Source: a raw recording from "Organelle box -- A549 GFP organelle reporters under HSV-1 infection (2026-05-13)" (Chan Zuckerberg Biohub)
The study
Live A549 human lung adenocarcinoma cells, each well carrying one of eight GFP organelle markers, are filmed uninfected or with mCherry-tagged herpes simplex virus 1 at MOI 3 on a spinning-disk confocal.

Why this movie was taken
It is one field of the uninfected control, well A2 (9 fields filmed with this marker; 16 infected fields in well B2). Nobody chose it for what it shows. Top left: GFP-tagged GOLGA2 (Golgi apparatus), a maximum projection that may not span the cells' whole depth. Top right: label-free phase reconstructed from brightfield, one plane. Bottom left: the viral mCherry channel, one plane; no virus was added to this well. Bottom right: Hoechst (DNA), one plane. 0.352 µm per pixel. Only 8 frames, at 0, 3, 6, 9, 12, 15, 18 and 21 h after virus was added to the infected wells; cells can move, divide or detach unseen between frames. Contrast is fixed; fluorescence is shown with gamma 0.7 and bright parts can saturate. Bleaching, drift and focus are uncorrected. Fields of one well may overlap and are not independent replicates.

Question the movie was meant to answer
Without virus, do Golgi appearance, nuclei, cell shape and cell number change over 21 h, and what does the mCherry channel show, as a baseline for the infected wells?

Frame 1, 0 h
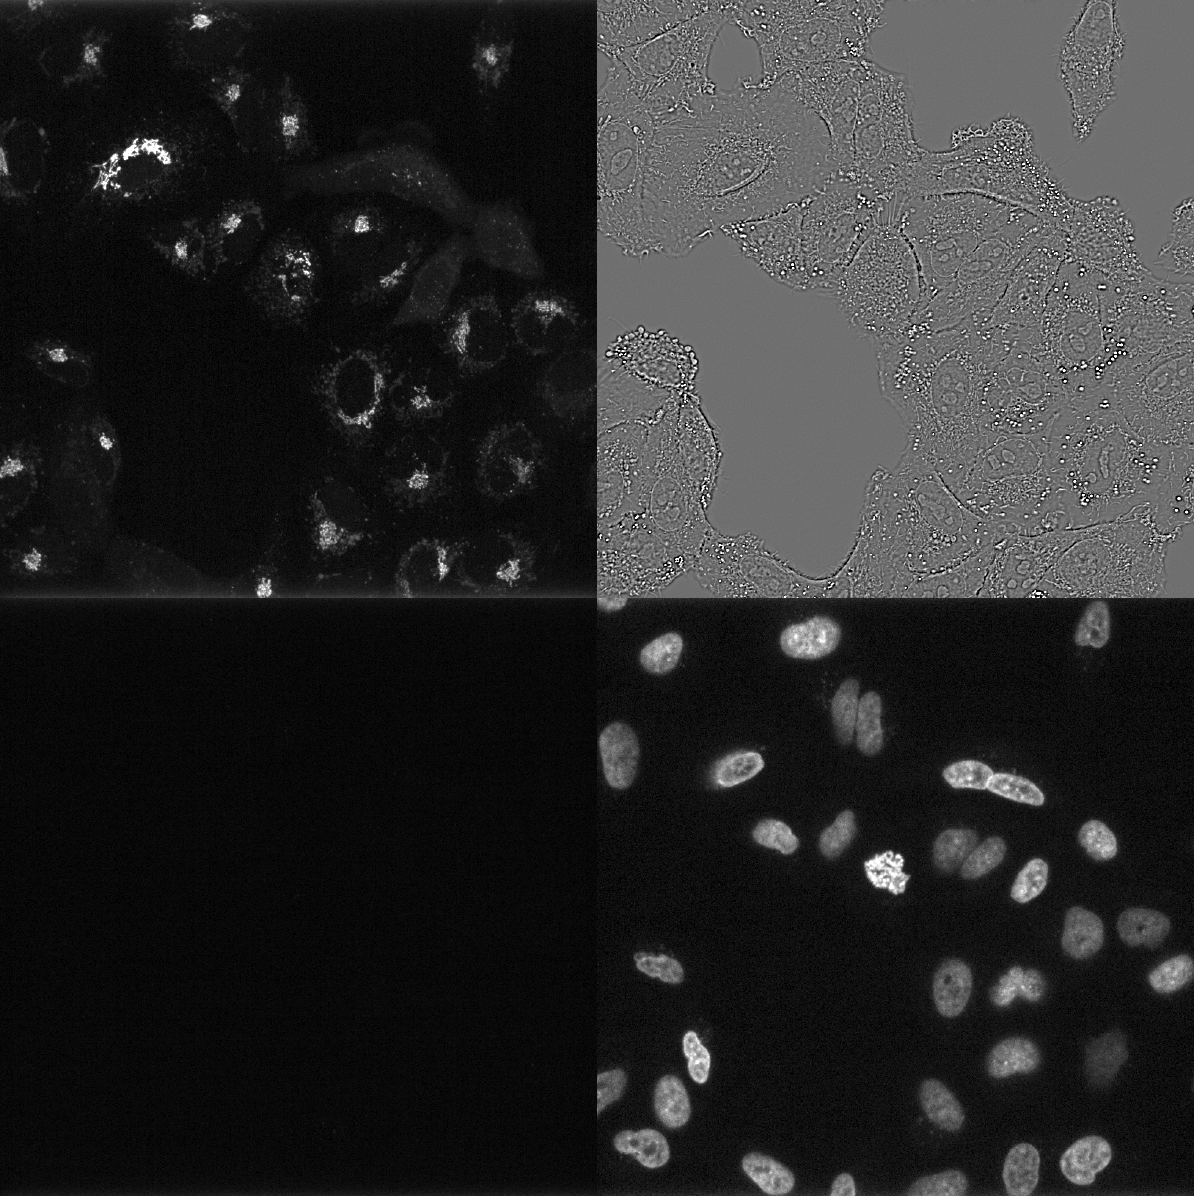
These are A549 lung carcinoma cells, an epithelial line, growing as a patchy sheet with about a quarter of the substrate still open for spreading and division. GOLGA2 (GM130) is a matrix protein of the cis-Golgi, where cargo from the ER enters the secretory stack. In interphase, microtubules and dynein normally gather the stacks into a ribbon near the centrosome. Herpes simplex virus 1 is known from other work to fragment and disperse the Golgi (PMC5572415), and this virus-free well shows how much it varies without infection.

At 0 h most cells hold a compact juxtanuclear Golgi, but some wrap it partly or almost wholly around the nucleus. A few neighbouring cells instead carry weak, diffuse GFP with scattered puncta, perhaps because the tagged protein is not well incorporated into Golgi membranes there. One cell is entering mitosis: its chromatin has condensed into bright, separate threads, as in late prophase or prometaphase, and its Golgi is broken into pieces, fitting the known mitotic disassembly of the ribbon. Other nuclei are mostly smooth ovals with nucleoli, though some are lobed or closely paired, which could mean binucleate cells, recent daughters or touching neighbours. Most cells are flat and joined, many with refractile granules, probably lipid droplets or vesicles. One cell at the left side of the larger gap is instead contracted and densely granular, yet keeps an uncondensed nucleus and a compact Golgi. The mCherry channel shows no cell-shaped signal, as expected without virus.

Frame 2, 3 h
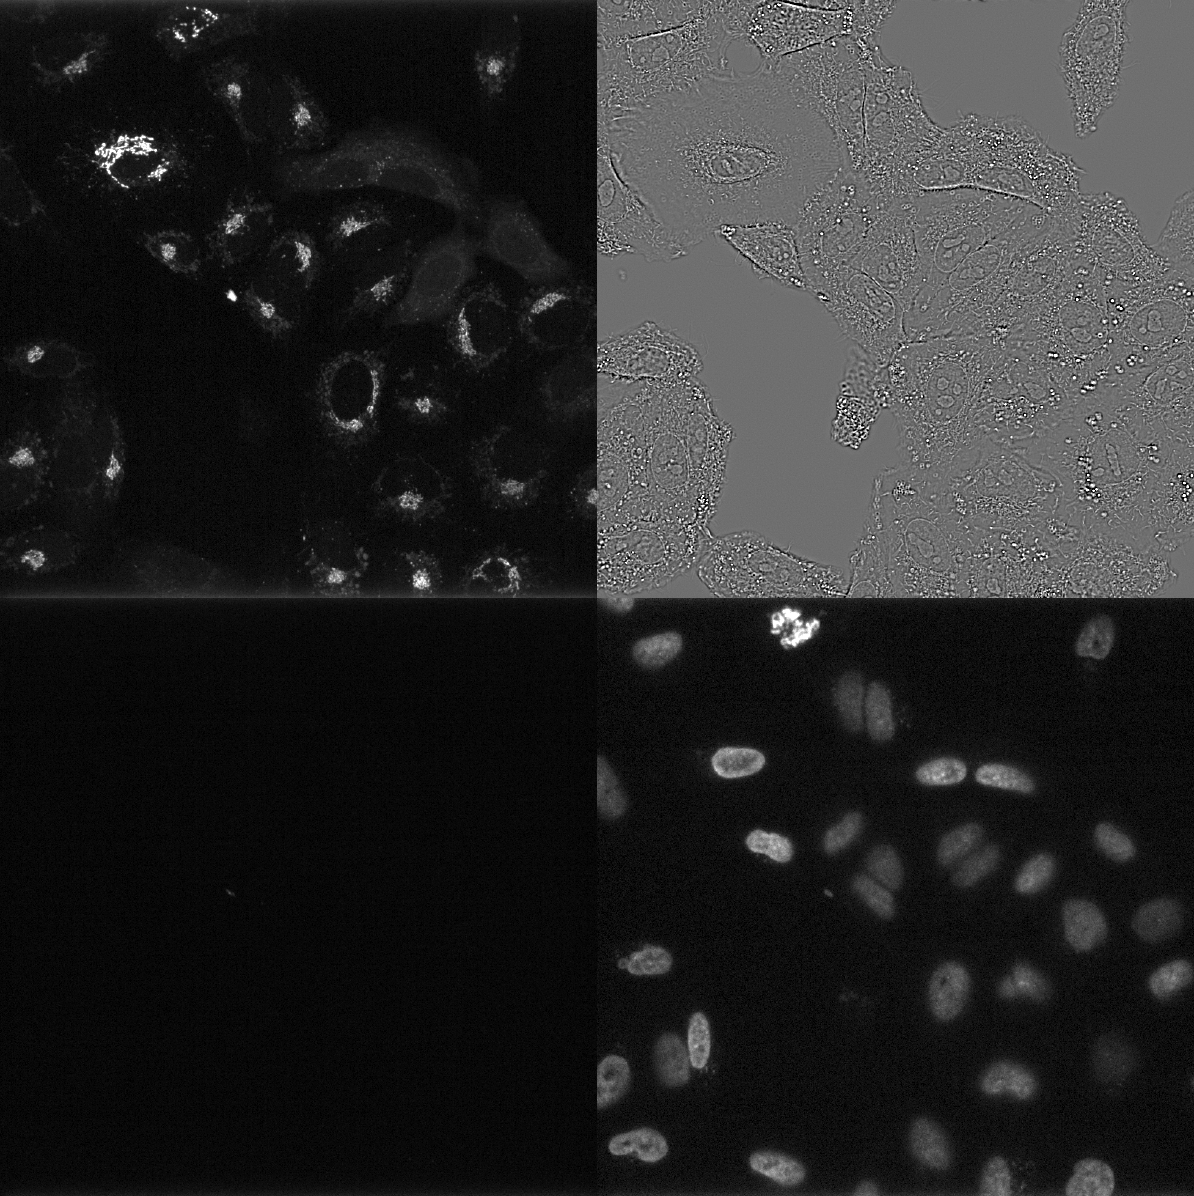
The cell that was entering mitosis at 0 h has divided: two smooth, dimmer nuclei now lie side by side where its condensed chromosomes were. Each daughter already has a compact Golgi, one on each outer side of the nuclear pair, so GOLGA2-bearing fragments were shared out and gathered again within 3 h. In other cells, Cdk1 phosphorylation of GM130 promotes binding that blocks its membrane tether p115 (PMC6754406); its loss at mitotic exit should let tethering resume, while dynein draws the stacks inward. Near the top edge, another cell has taken the reverse path, its chromatin condensing and its compact Golgi breaking into bright clumps. Golgi fragmentation here thus accompanies mitosis, without virus.

Most interphase Golgi stay compact or ring-shaped while cells shift and spread at the sheet's margins. The contracted, granular cell left of the larger gap has flattened and kept its compact Golgi, so such contraction is reversible within 3 h. A granular body without a clear nucleus now juts into the gap from the opposite margin, possibly a cell fragment or retracting protrusion. The only clear mCherry spot coincides with GFP and Hoechst signal, so it is probably autofluorescent debris. Nuclear Hoechst signal has fallen by about half, which could be focus, bleaching or dye loss.

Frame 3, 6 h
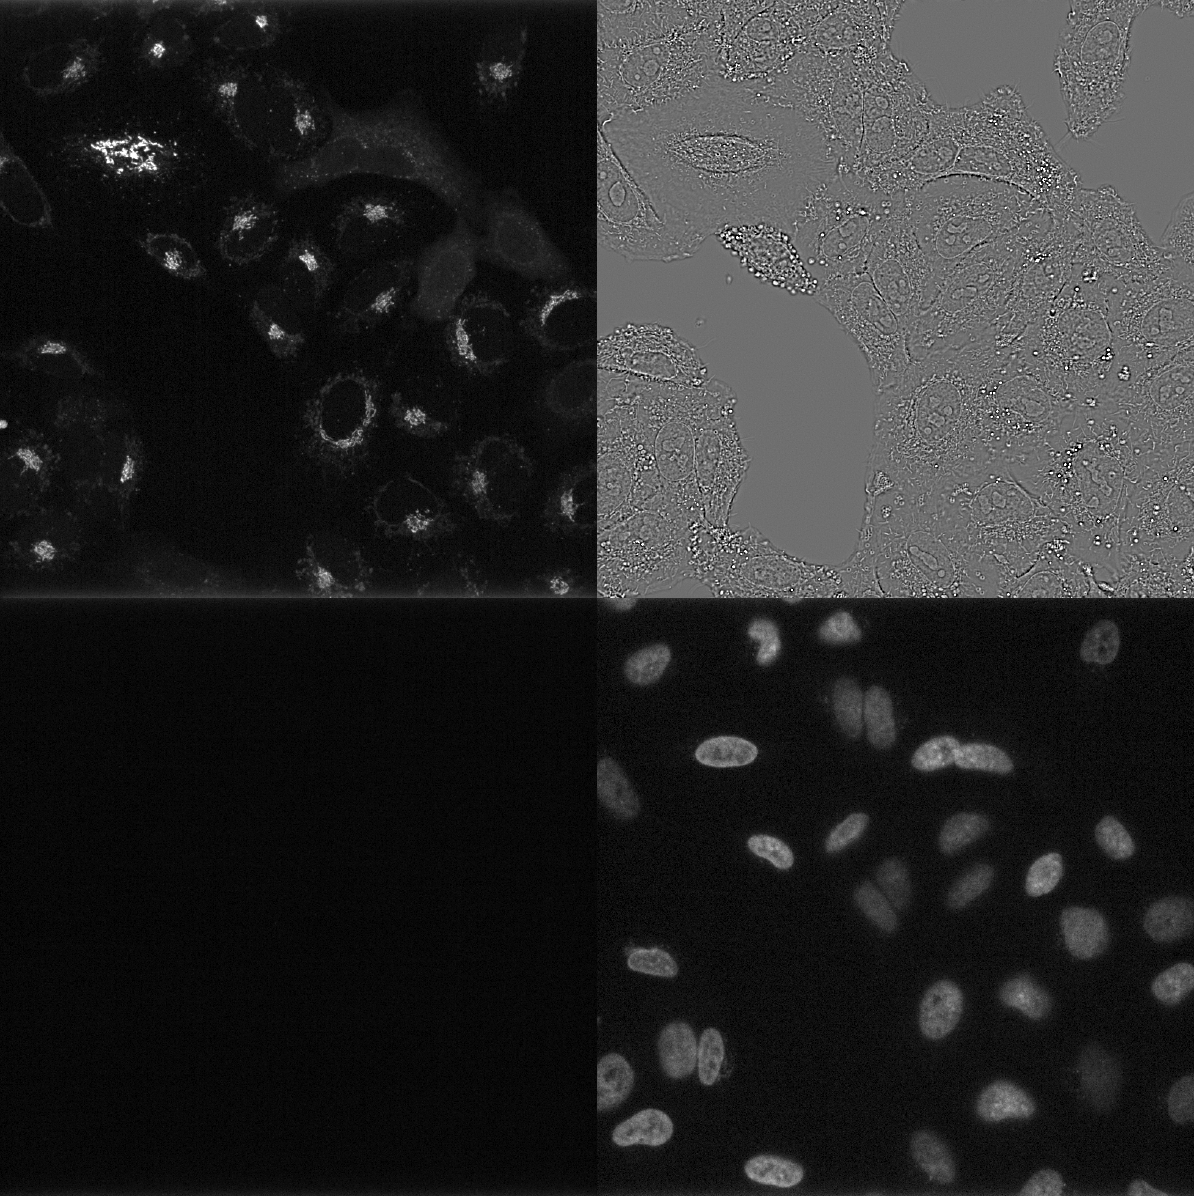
The dividing cell near the top edge has finished mitosis: two nuclei, one curved and one angular, have replaced its condensed chromosomes. Each daughter has a compact Golgi where the mother had scattered clumps, so a second cell shows Golgi breakup being reversed within one 3 h interval. The irregular nuclei probably reflect recent envelope reassembly around the chromosome mass. No new cell has entered visible mitosis.

A closely apposed nuclear pair in the sheet's centre has moved apart, each with its own Golgi, while the two nuclei in the weak, diffuse-GFP region, separate at 3 h, touch again. Nuclear contact alone therefore does not identify binucleate cells, although this second pair lies inside one continuous outline of diffuse GFP, as expected of a single cell. The large flat cell's Golgi has changed from a partial ring to a bright band over an elongated nucleus, showing interphase remodelling.

A spindle-shaped cell at the gap has contracted into a granular, refractile body without condensing its chromatin, suggesting altered adhesion or contractility rather than mitosis. The separate granular body that jutted into the gap farther along the margin has retracted or detached. The mCherry spot is gone, supporting loose debris.

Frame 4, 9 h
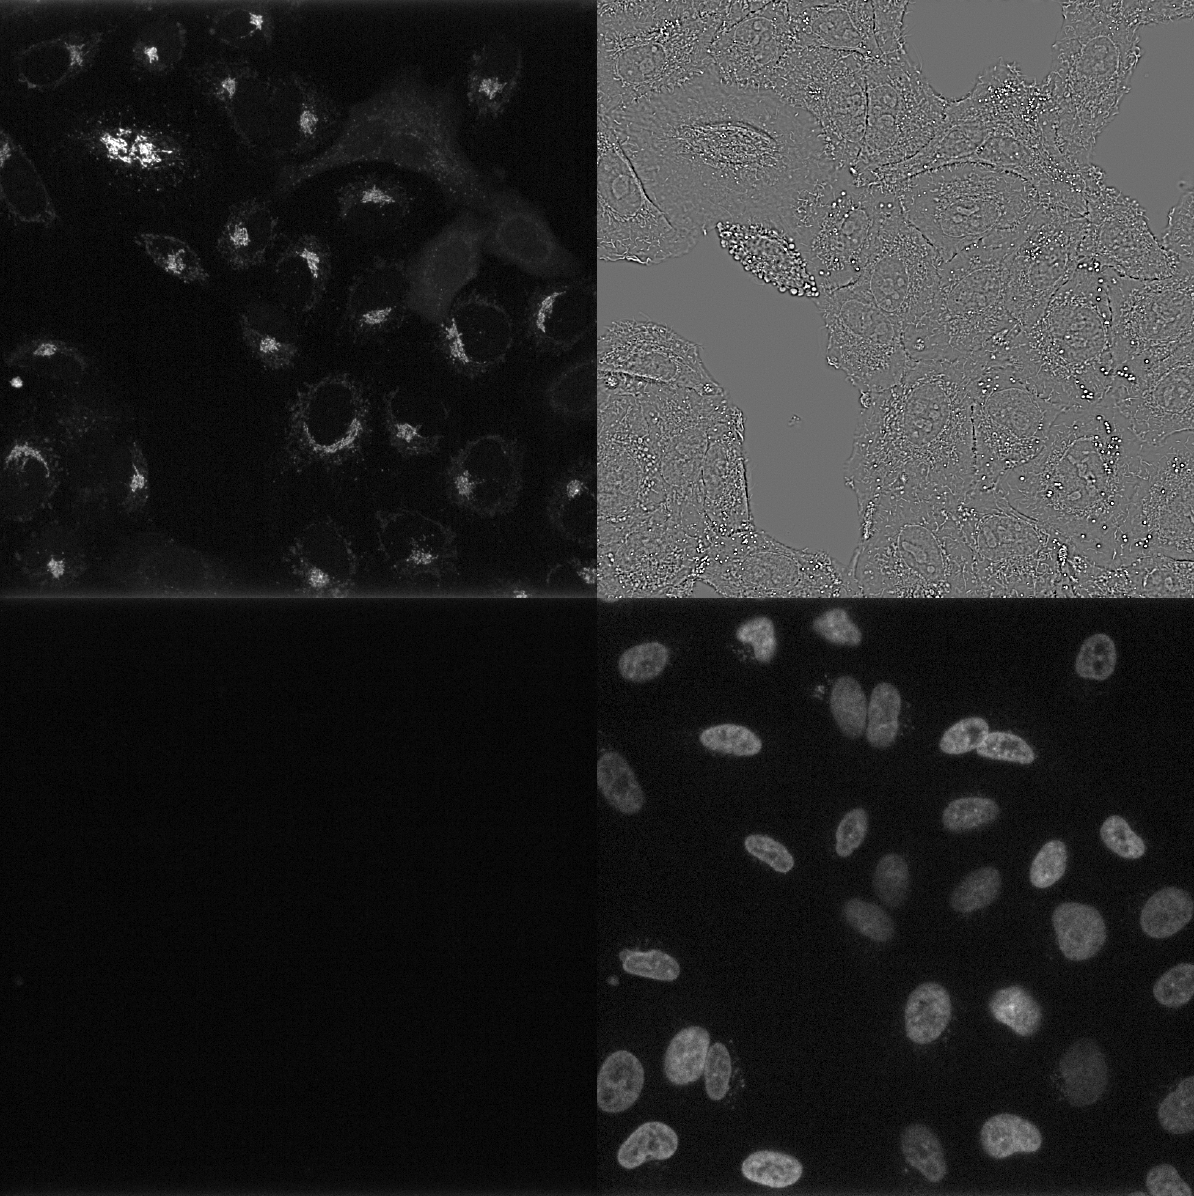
The sheet is spreading into open substrate while its cells stay in interphase, since no nucleus now shows condensed chromosomes. The formerly isolated cell at the upper gap has flattened against the main sheet, and cells bordering the larger gap have advanced, probably by actin-driven protrusion; open substrate has fallen from 21% of the field at 6 h to 16%. The contracted cell remains refractile yet keeps an uncondensed nucleus and compact Golgi, so contraction has not visibly led to death.

Golgi ribbons still remodel without fragmenting fully: one in the lower left colony has opened from a clump into a crescent. The curved daughter nucleus remains notched where its Golgi sits, so indentation by the centrosomal region may contribute beyond recent envelope reassembly. Faint Hoechst-channel puncta lie in the same perinuclear areas as several Golgi but rarely on their brightest parts, and the very bright Golgi of the large flat cell is almost absent from that channel. Dye or autofluorescence in lysosomes is therefore likelier than GFP bleed-through.

Several nuclei look clearer again, favouring focus over bleaching alone for the earlier dimming. The only clear mCherry signal is a faint spot matched in GFP and Hoechst, again consistent with debris.

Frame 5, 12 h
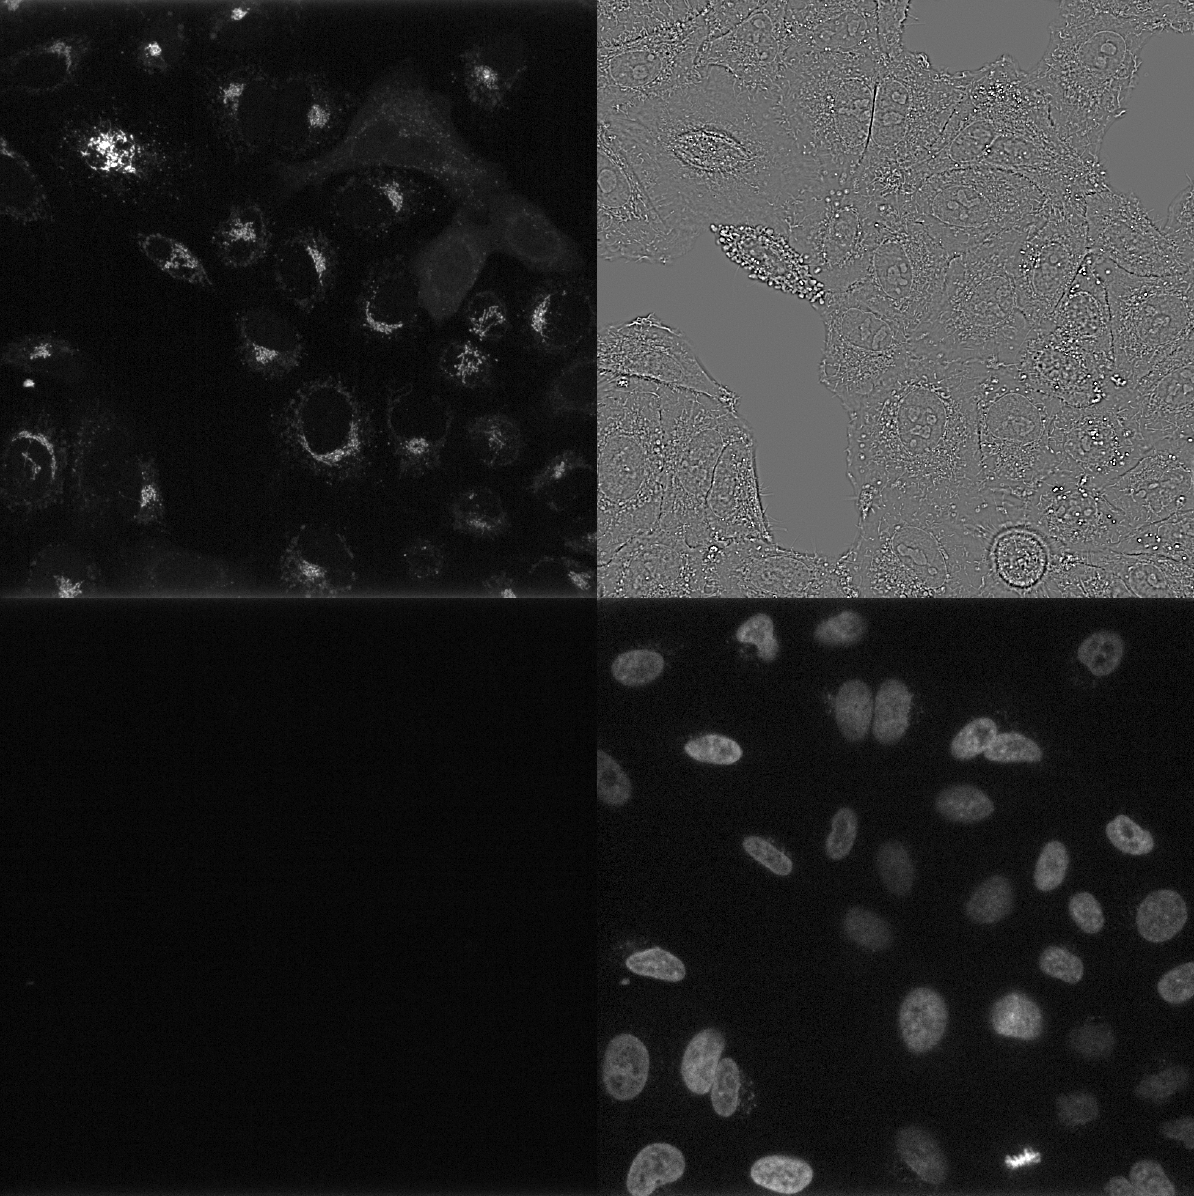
Division has resumed in the right-hand part of the sheet. Two cells whose large nuclei were intact at 9 h, probably in G2 with replicated DNA, have each been replaced by two smaller nuclei, so they passed through mitosis unseen within 3 h. Each daughter again holds a Golgi, but several are open and branched across the nucleus rather than tight clumps, perhaps because ribbon reassembly is unfinished. A paired set at the right edge may be a third division, but a neighbour could have moved in.

Near the bottom edge, another cell is caught in metaphase: it has rounded up and its chromosomes form a bright plate, while its Golgi band has broken into faint scattered puncta. Mitotic Golgi dispersal thus occurs here without virus.

Interphase ribbons keep remodelling, two becoming longer arcs around their nuclei. The contracted cell survives, its Golgi now looser along the nucleus. No cell-shaped mCherry appears, only the faint debris spot.

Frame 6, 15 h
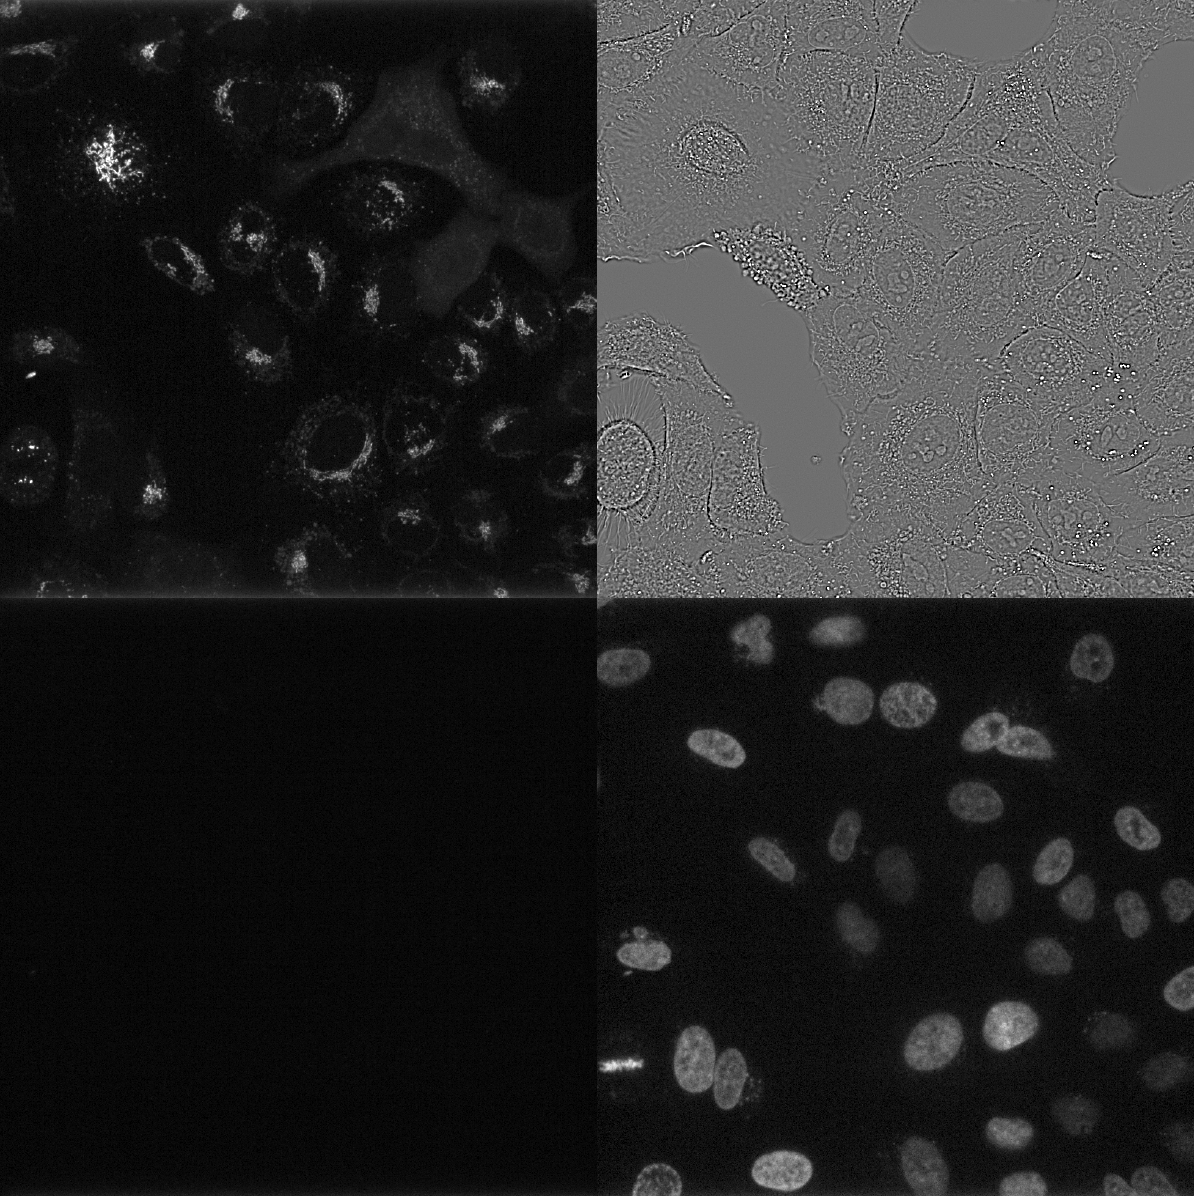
The cells keep dividing, so mitosis remains the clearest cause of Golgi breakup without virus. The bottom-edge metaphase cell has finished: two nuclei replace its plate, and the upper daughter has a gathered Golgi, though the lower one's is hard to judge. A large nucleus at the right has also been replaced by two smaller ones, each with a Golgi, so that cell divided unseen. At the left edge, the cell with an arc-shaped Golgi has rounded into metaphase, held by radial retraction fibres; its ribbon has become bright GOLGA2 clumps in haze, sorted into two groups on opposite sides of the chromosome plate. That arrangement would give each daughter a share, probably through association with the spindle. A bottom-left neighbour's chromatin is clumping as its Golgi fades, probably prophase.

The daughters with branched Golgi at 12 h now hold more consolidated arcs or clumps, supporting unfinished reassembly. The upper-centre nuclear pair has rounded, with its Golgi opened into crescents, one nucleus coarsely textured, perhaps nearing mitosis. In a large central cell the Golgi has scattered into puncta around a short remaining arc while its nucleus is still uncondensed, so loosening can come before visible chromatin condensation or occur apart from it. Small Hoechst-positive bodies beside a left-hand nucleus could be micronuclei or nuclear blebs. The mCherry channel still shows no cell-shaped signal.

